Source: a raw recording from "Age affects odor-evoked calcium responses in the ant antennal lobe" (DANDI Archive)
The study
The authors image odour responses in the antennal lobe of living clonal raider ants (Ooceraea biroi), to ask whether odour coding differs between young, nurse-like ants (about two weeks) and older, forager-like ants (about two months). Ants received five general odorants or two alarm pheromones, at 3% or 48%, or paraffin oil solvent.

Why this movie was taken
It is one trial of many in that comparison: a 15-day-old worker given 3% ethylpyrazine, a general odorant, triggered from 2.4 to 7.4 s. GCaMP6s labels Orco-positive olfactory sensory axons in the glomeruli (brighter when calcium rises). Two-photon imaging of the right lobe; up is lateral, right is anterior, though the picture may be rotated or mirrored. Top row: mean of 4 planes 25-70 µm deep; bottom: mean of 4 planes 85-130 µm deep; glomeruli elsewhere are missed. Left: fluorescence, contrast set per row. Right: dF/F against the first 3 volumes (dark grey no change, brighter a rise, black a fall). 40 volumes 1.21 s apart, 0-47.18 s; pixels 0.385 µm. Aligned in x and y only; depth motion and bleaching are uncorrected and can change brightness.

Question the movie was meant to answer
Does calcium change in the imaged glomeruli around the odour, and if so where, when and in which direction?

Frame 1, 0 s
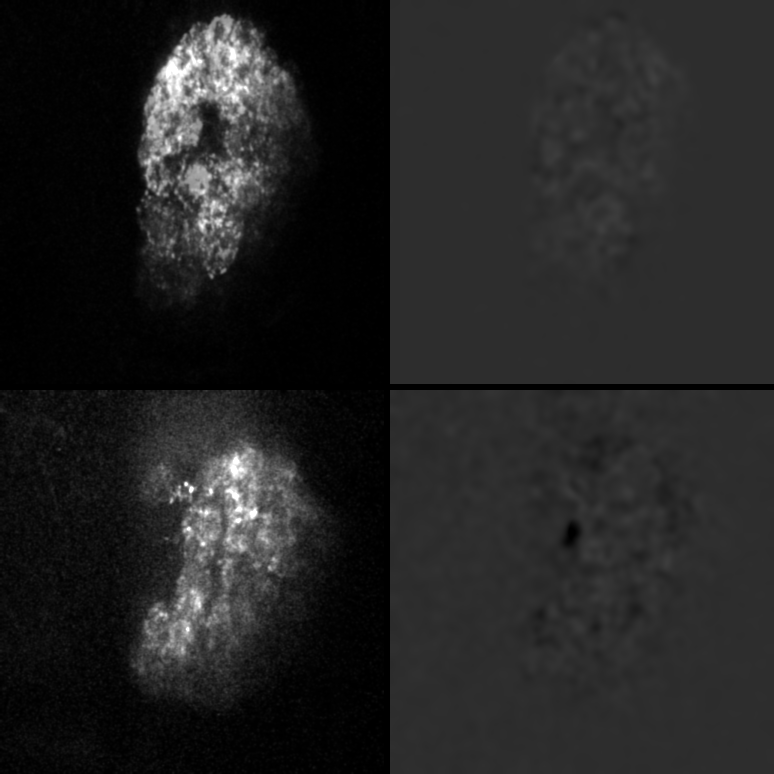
The antennal lobe is the ant's first olfactory relay. Sensory neurons in the antenna send axons here, and in insects generally, axons expressing the same receptor converge on one glomerulus, where they excite projection neurons and local interneurons. Clonal raider ants have around 500 glomeruli, so an odour can be represented by which few of them become active. When an odorant opens receptor-Orco channels, spikes reach the axon terminals and calcium enters; GCaMP6s reports that presynaptic input, with a decay slow enough to outlast the spikes. This trial asks which glomeruli, if any, 3% ethylpyrazine recruits in a young worker.

No odour has been triggered yet. Resting GCaMP6s outlines packed axon terminals in the shallow planes and dimmer, patchier ones in the deep planes. Indicator level, axon density and depth shape this brightness, but the deep axons may also start with raised calcium: they are almost twice as bright here as before a 3-hexanone trial in the same ant, while the shallow axons are only about a quarter brighter. An earlier stimulus could leave such a state, although the order of trials is not known.

Most of the lobe sits near baseline. The exception is a compact cluster of puncta at the posterior edge of the deep tissue, well below its reference. Because this volume is part of that three-volume reference, the cluster must be brighter in at least one of the next two volumes, through spontaneous activity or tissue movement.

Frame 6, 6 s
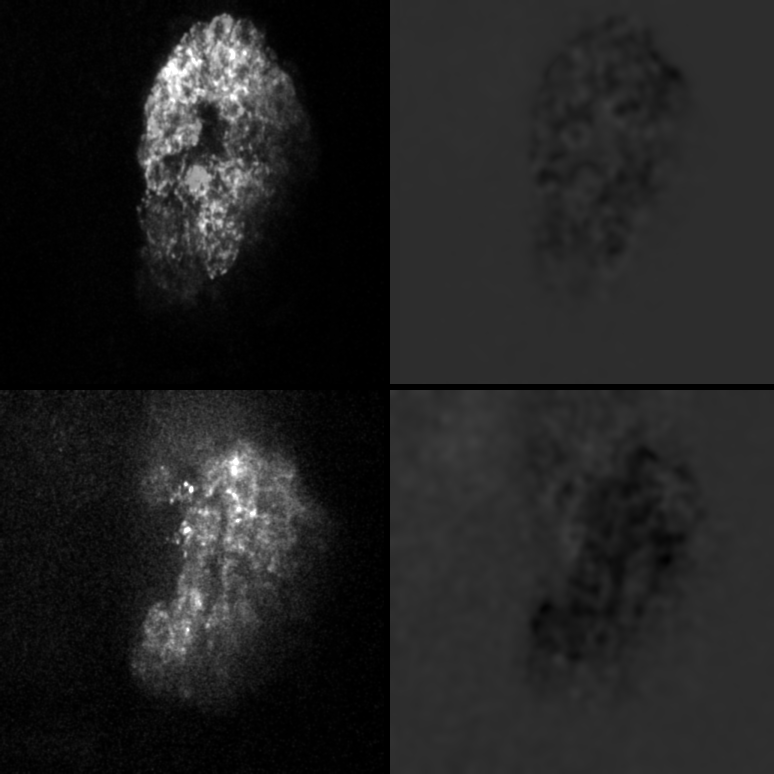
The imaged sensory axons show no clear calcium rise by 6 s, 3.6 s after the odour trigger. Instead, the deep glomeruli fall broadly from 4-5 s, to about 10% below baseline at 6 s, and the shallow ones dip by about 5%. The planes can report input: in the same ant, 3-hexanone raised these deep axons by more than half by 6 s. Odour could lower terminal calcium by inhibiting receptor neurons or through GABA from local interneurons; fly sensory axon terminals carry inhibitory GABA receptors (PMC4994068). The fall starts at about the delay of the 3-hexanone response, so odour-driven suppression is possible, as is decay of calcium that was raised beforehand. Most deep axons keep their pattern, so a large depth shift is a weaker explanation.

A faint, diffuse signal posterior and lateral to the lobe rises from about 5 s to a peak at 6 s. It also rises in the 3-hexanone trial, so it follows stimulus delivery rather than the lobe's dimming; its source cannot be identified here.

A few patches at the lateral and posterior edges of the deep tissue brighten at about 4 s, but darker patches appear beside them and the gains largely disappear by 5 s. That pattern suits small movements better than sustained receptor input. The posterior puncta were already brightening before odour could have acted, so their rise did not begin with the odour.

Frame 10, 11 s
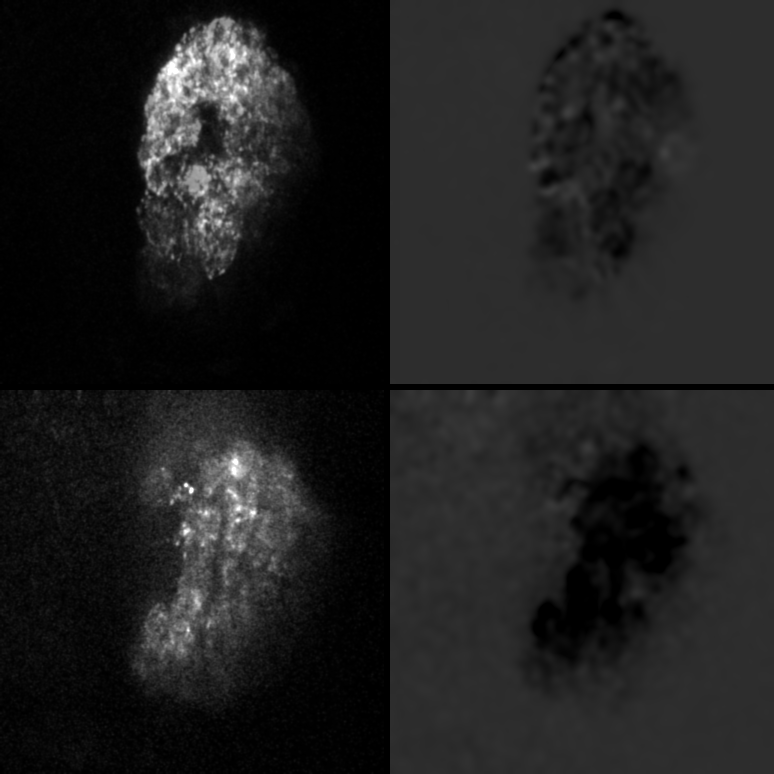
The deep sensory axons lose much more signal, but no glomerulus shows a sustained calcium rise, either before the odour ends at 7.4 s or by 11 s. The deep axons are about 13% below baseline at 8 s and 22% below at 11 s, the lowest point so far. The steepest drop comes between 8 and 10 s, after odour offset.

Bleaching alone should not speed up like this. Odour-driven suppression remains possible, since GCaMP6s lags falling calcium, but it would have to outlast the stimulus and span many glomeruli. Decay of calcium raised before the trial would also be broad and slow. The shallow lobe gains a dark lateral rim and a faint bright patch at its anterior edge, so the tissue does move a little. Yet the deep puncta keep their positions through the steepest fall, which makes depth shift an unlikely main cause.

The diffuse signal outside the lobe, which peaked at 6 s, is back near its starting level by 11 s. It is the only rise that follows the stimulus period, and it does not come from an identifiable glomerulus.

A streak of posterior axons brightens at 7-8 s beside a dark spot, then fades by 10 s, which is more like movement than receptor input. Recovery over the next seconds would favour a reversible cause over bleaching, but would not by itself separate inhibition from movement.

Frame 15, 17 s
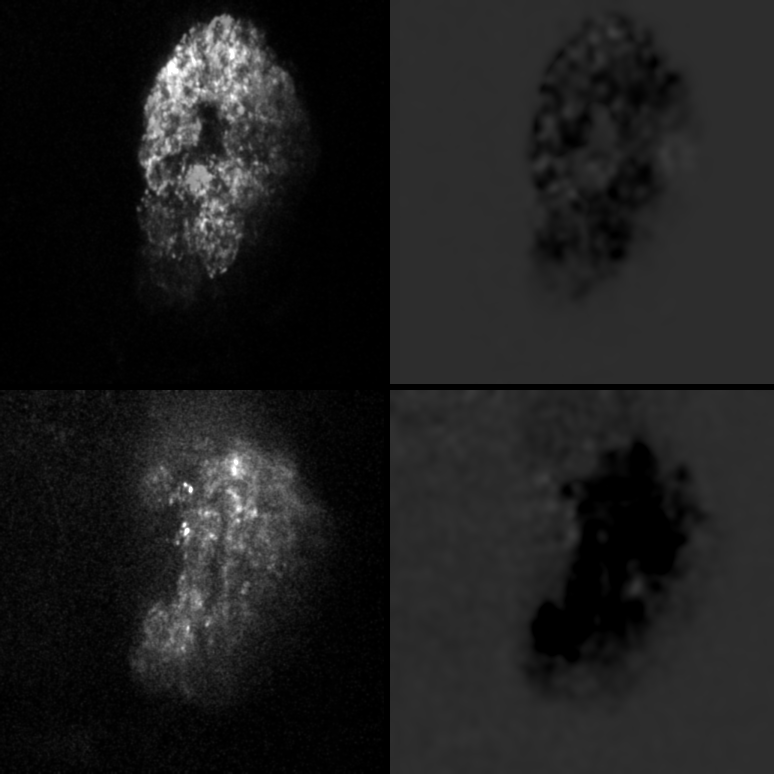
No imaged glomerulus shows a calcium rise that could be read as a late or odour-offset response, and the deep sensory axons have not recovered by 17 s, almost 10 s after the odour ended. Their deficit levels off at about a quarter between 12 and 15 s, then deepens a little at 16-17 s. Inhibition that simply tracked the odour should have begun lifting by now, even allowing for slow GCaMP6s kinetics. The bright posterior puncta stay near baseline while the axons beside them dim, and the deep pattern is largely intact, so neither uniform bleaching nor tissue leaving the planes explains the loss well. Raised calcium relaxing toward rest looks likelier, with some bleaching; prolonged presynaptic suppression is not excluded.

The shallow axons also dim, but unevenly: the anterior and medial part of the lobe darkens at 13 s, partly returns at 15 s, and darkens again at 16-17 s. The dark lateral rim fades by 17 s as the lobe edge shifts slightly, which points to tissue moving between volumes. The faint gain at the anterior edge persists without growing, so it probably marks displaced tissue rather than an activated glomerulus.

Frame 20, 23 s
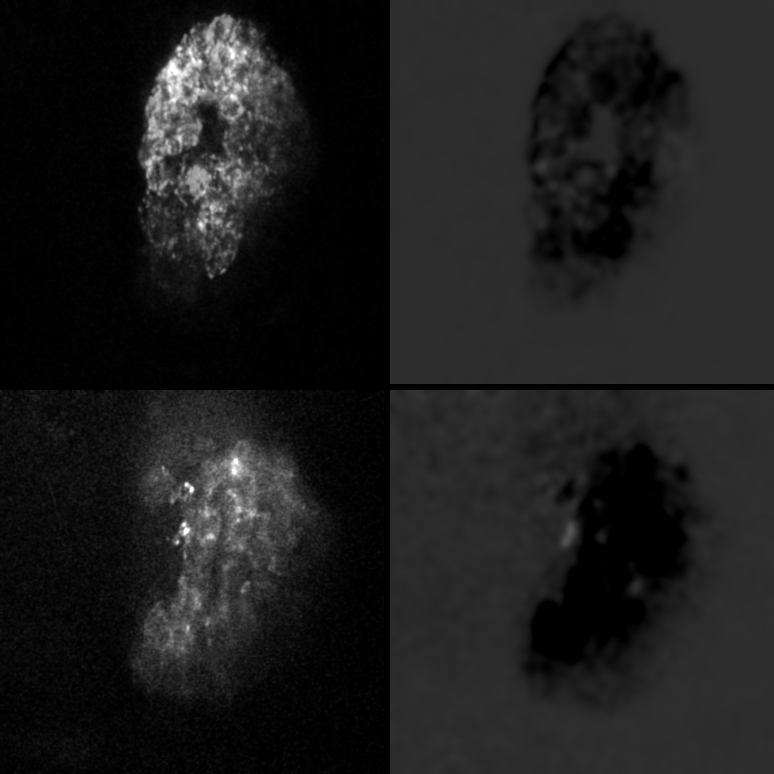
The medial shallow axons keep dimming, but no imaged glomerulus shows a convincing odour response. Their loss has built up gradually since about 5 s; it passes a quarter at 18 s, which makes it stand out, and is almost 30% by 23 s. The medial tongue of terminals looks sparser. Some of this is movement: a ring-shaped glomerulus beside the central gap is indistinct at 17 s and clear again at 18 s, so the planes step between slightly different views. Slow calcium loss and bleaching probably contribute, and local presynaptic suppression cannot be ruled out. The bright round glomerulus just lateral to the tongue stays near baseline, but its flat centre may be at the detector's limit and so would hide small changes.

The lateral tip of the lobe flips between darker and brighter than baseline at 18-21 s, consistent with continuing movement. The deep axons hold at 19 s, then darken again, to about a third below baseline at 23 s.

A small posterior cluster of deep axonal puncta brightens from 21 to 23 s. Its lateness and the puncta's changing outlines suggest displacement or spontaneous activity rather than ethylpyrazine input.

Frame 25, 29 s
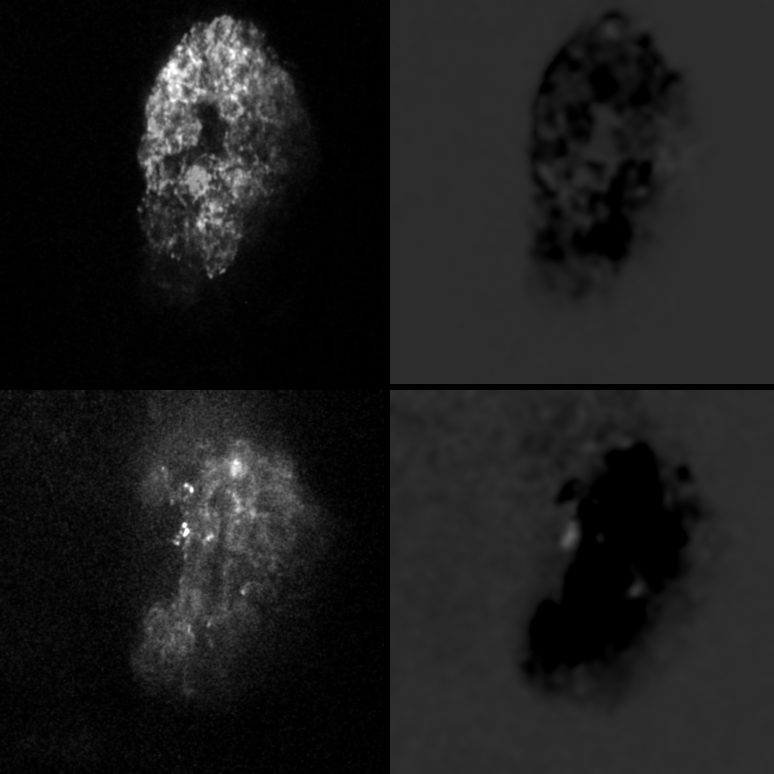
No odour-linked calcium rise appears in the imaged sensory axons between 23 and 29 s, now more than 20 s after ethylpyrazine ended. The deep axons sink further, to almost 40% below baseline, with no recovery but at a slowing rate. This weakens simple odour-locked inhibition as the cause. It fits raised calcium relaxing toward rest with some bleaching; after 3-hexanone in the same ant, calcium in these deep axons likewise takes tens of seconds to fall.

The posterior cluster of deep puncta stays bright to 25 s, nearly loses its gain at 27-28 s, then regains it at 29 s. Spontaneous calcium activity could fluctuate this way, but at 29 s small gains also appear at the lateral tips of both the shallow and deep lobe, so movement carrying bright axons through the planes seems likelier. A faint patch within the anterior deep lobe holds steady instead, which probably marks displaced tissue.

The shallow axons lose signal more patchily, with rounded, roughly glomerulus-sized dark spots sharpening from 25 s beside terminals near baseline. Local presynaptic suppression could produce such a mosaic, but so could a small depth shift across tightly packed glomeruli, and the late onset favours the shift.

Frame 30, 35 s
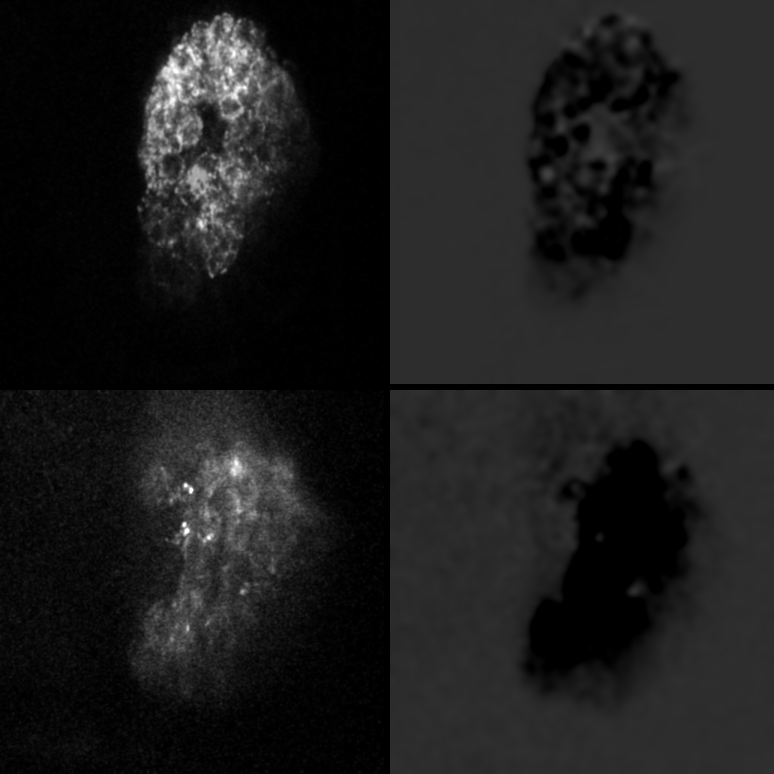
The imaged sensory axons still show no odour-linked calcium rise, almost 28 s after ethylpyrazine ended, and the deep lobe has not recovered, now about 40% below baseline.

The posterior deep puncta hold their gain to 33 s, then return to about baseline by 35 s. Gains at the lateral tip of the deep lobe peak at 30-31 s and fade over the same few seconds. Two separate sites fading together fit tissue movement better than independent spontaneous activity, though a shared calcium change is possible. The faint anterior patch persists.

In the shallow lobe, several glomeruli look like rings, with bright rims around dim centres, and the dark spots become rounder and more distinct beside terminals near baseline. The clearest ring, beside the central gap, was already visible at 2 s, before odour could have acted, and has come and gone since; it is now sharper. In most honeybee glomeruli, sensory axons end in the outer cortex and leave the core free (PMC3807565). If ant glomeruli are similar here, a small depth shift that cuts through their cores would make such rings without any change in calcium. Suppression confined to individual glomeruli is not excluded, but its timing does not follow the odour.

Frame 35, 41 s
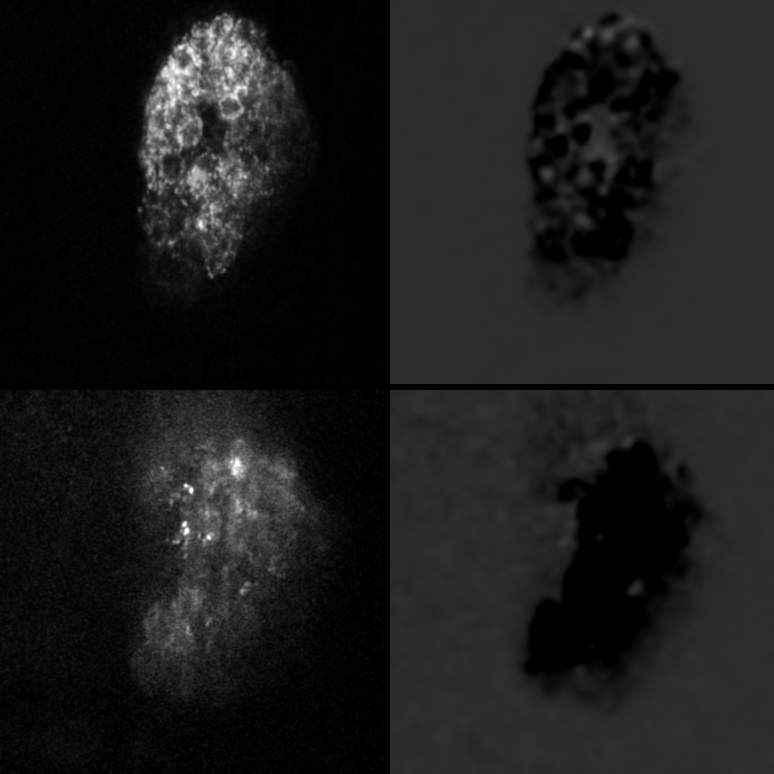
The imaged sensory axons settle into a nearly stable state with no odour-linked calcium rise, almost 34 s after ethylpyrazine ended. The deep lobe stays far below baseline, and the same shallow glomeruli remain dark beside neighbours near baseline.

At 40 s, the shallow mosaic blurs, with separate dark spots along the posterior side running together and a small near-baseline patch between them darkening. By 41 s the earlier pattern is back almost spot for spot. Terminals in many glomeruli are unlikely to change calcium and return together within about 1 s, especially with slow GCaMP6s, so this is probably brief tissue movement. It shows that small shifts can alter this mosaic, supporting displacement as its cause without excluding a steady loss of presynaptic calcium.

The posterior deep puncta gain signal at 39 s and lose most of it by 40 s, again too briefly to suggest sustained receptor input. The ring-shaped glomeruli persist, as does the faint anterior deep patch.

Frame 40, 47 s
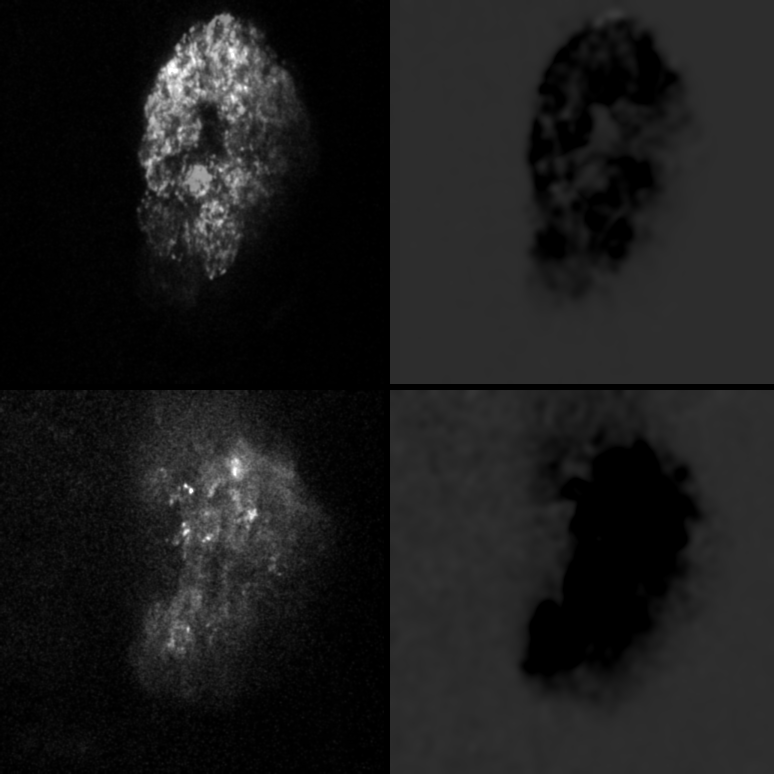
The imaged sensory axons end the trial with no odour-linked calcium rise, almost 40 s after ethylpyrazine ended. The deep lobe never recovers, ending more than 40% below baseline, and its faint anterior patch fades from 44 s and is gone by 46-47 s, as expected if displaced tissue leaves the planes. A gain at the deep lateral edge at 42 s lasts only one volume.

The shallow mosaic loosens at 46 s and rearranges at 47 s, when the terminals return close to the view of the opening volumes. Ring-shaped glomeruli lose their outlines, posterior dark spots merge, and the medial tongue of terminals looks fuller, regaining about a quarter of its loss. So much of the mosaic was movement, while the remaining shallow deficit needs another cause, such as bleaching or lower calcium. Different puncta stand out in the deep lobe from about 44 s, which also fits movement, yet the deep axons stay dim as the shallow view returns. That argues against depth shift as the main cause of the deep loss. The deep axons end close to their brightness before 3-hexanone in the same ant, as expected if they began with raised calcium that relaxed to rest.

This trial therefore gives no convincing excitation by 3% ethylpyrazine here, but weak excitation or suppression could be masked, and responsive glomeruli may lie outside these planes.

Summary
Orco-positive sensory neurons carry odour signals from the antenna to antennal-lobe glomeruli, where they drive projection neurons and local interneurons. GCaMP6s reports calcium in their axons and terminals, so receptor input should appear as glomerulus-sized brightening that outlasts the spikes.

No such response was convincing here. Ethylpyrazine was triggered from 2.4 to 7.4 s. Brief gains at about 4 s and 7-8 s lay beside darker patches and faded, which suits movement. A faint signal outside the lobe peaked at 6 s, but its source is unknown. The deep axons began to fall at 4-5 s, dropped most steeply at 8-10 s, and ended more than 40% below baseline. They started almost twice as bright as before a 3-hexanone trial in the same ant and ended near that resting level. The loss was greatest where 3-hexanone excites most, so it probably reflects raised calcium relaxing to rest, with some bleaching; odour-driven suppression remains possible. The medial shallow axons dimmed gradually, passing a quarter at 18 s. A mosaic of rounded dark spots and rings sharpened from 25 s, blurred at 40 s, returned at 41 s, and at 47 s gave way to something close to the opening view. Those fast changes are probably tissue movement.

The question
The movie answers this partly. Fluorescence changes around the odour, but I cannot attribute it to odour-evoked calcium. No imaged glomerulus shows a sustained rise during the odour or afterwards (frames 2.4-47 s; compare 0 and 11 s). In the same ant, 3-hexanone nearly doubled deep fluorescence, so strong, lasting excitation would have been seen; a repeat ethylpyrazine trial in this ant also shows no broad rise. The clear direction is down: deep axons from 4-5 s, and medial shallow axons gradually. The deep fall begins at about the delay of a response, so some suppression is possible, but it steepens after the odour and persists to 47 s. At 47 s the shallow view returns while the deep axons stay dim, which argues against depth shift as the main cause there. Weak excitation, suppression, or responses outside these planes are not excluded.

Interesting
1. Several shallow glomeruli look like rings by 35 s, and the clearest is already visible at 2 s. Sensory terminals may concentrate in an outer shell, as in most honeybee glomeruli (PMC3807565), leaving a core for other neurites. Confidence is high for the rings, moderate for this cause. High-resolution stacks with a synaptic counterstain would test it.

2. The deep axons seem to start with raised calcium. An earlier odour could have left it, or the ant could have been spontaneously active. Confidence is high for the extra brightness, moderate for calcium as its cause. Longer recording before the odour, solvent-only trials, a known trial order and a calcium-insensitive label would test it.

3. Bright posterior deep puncta change repeatedly, gaining at 21-25 s and near baseline by 35 s, yet they do not share the deep loss. They could be spontaneously active axonal varicosities, but movement of stable, perhaps autofluorescent, spots is likelier. Confidence in activity is low. Faster volumetric imaging without odour, with a static reference label and antennal nerve block, would test it.

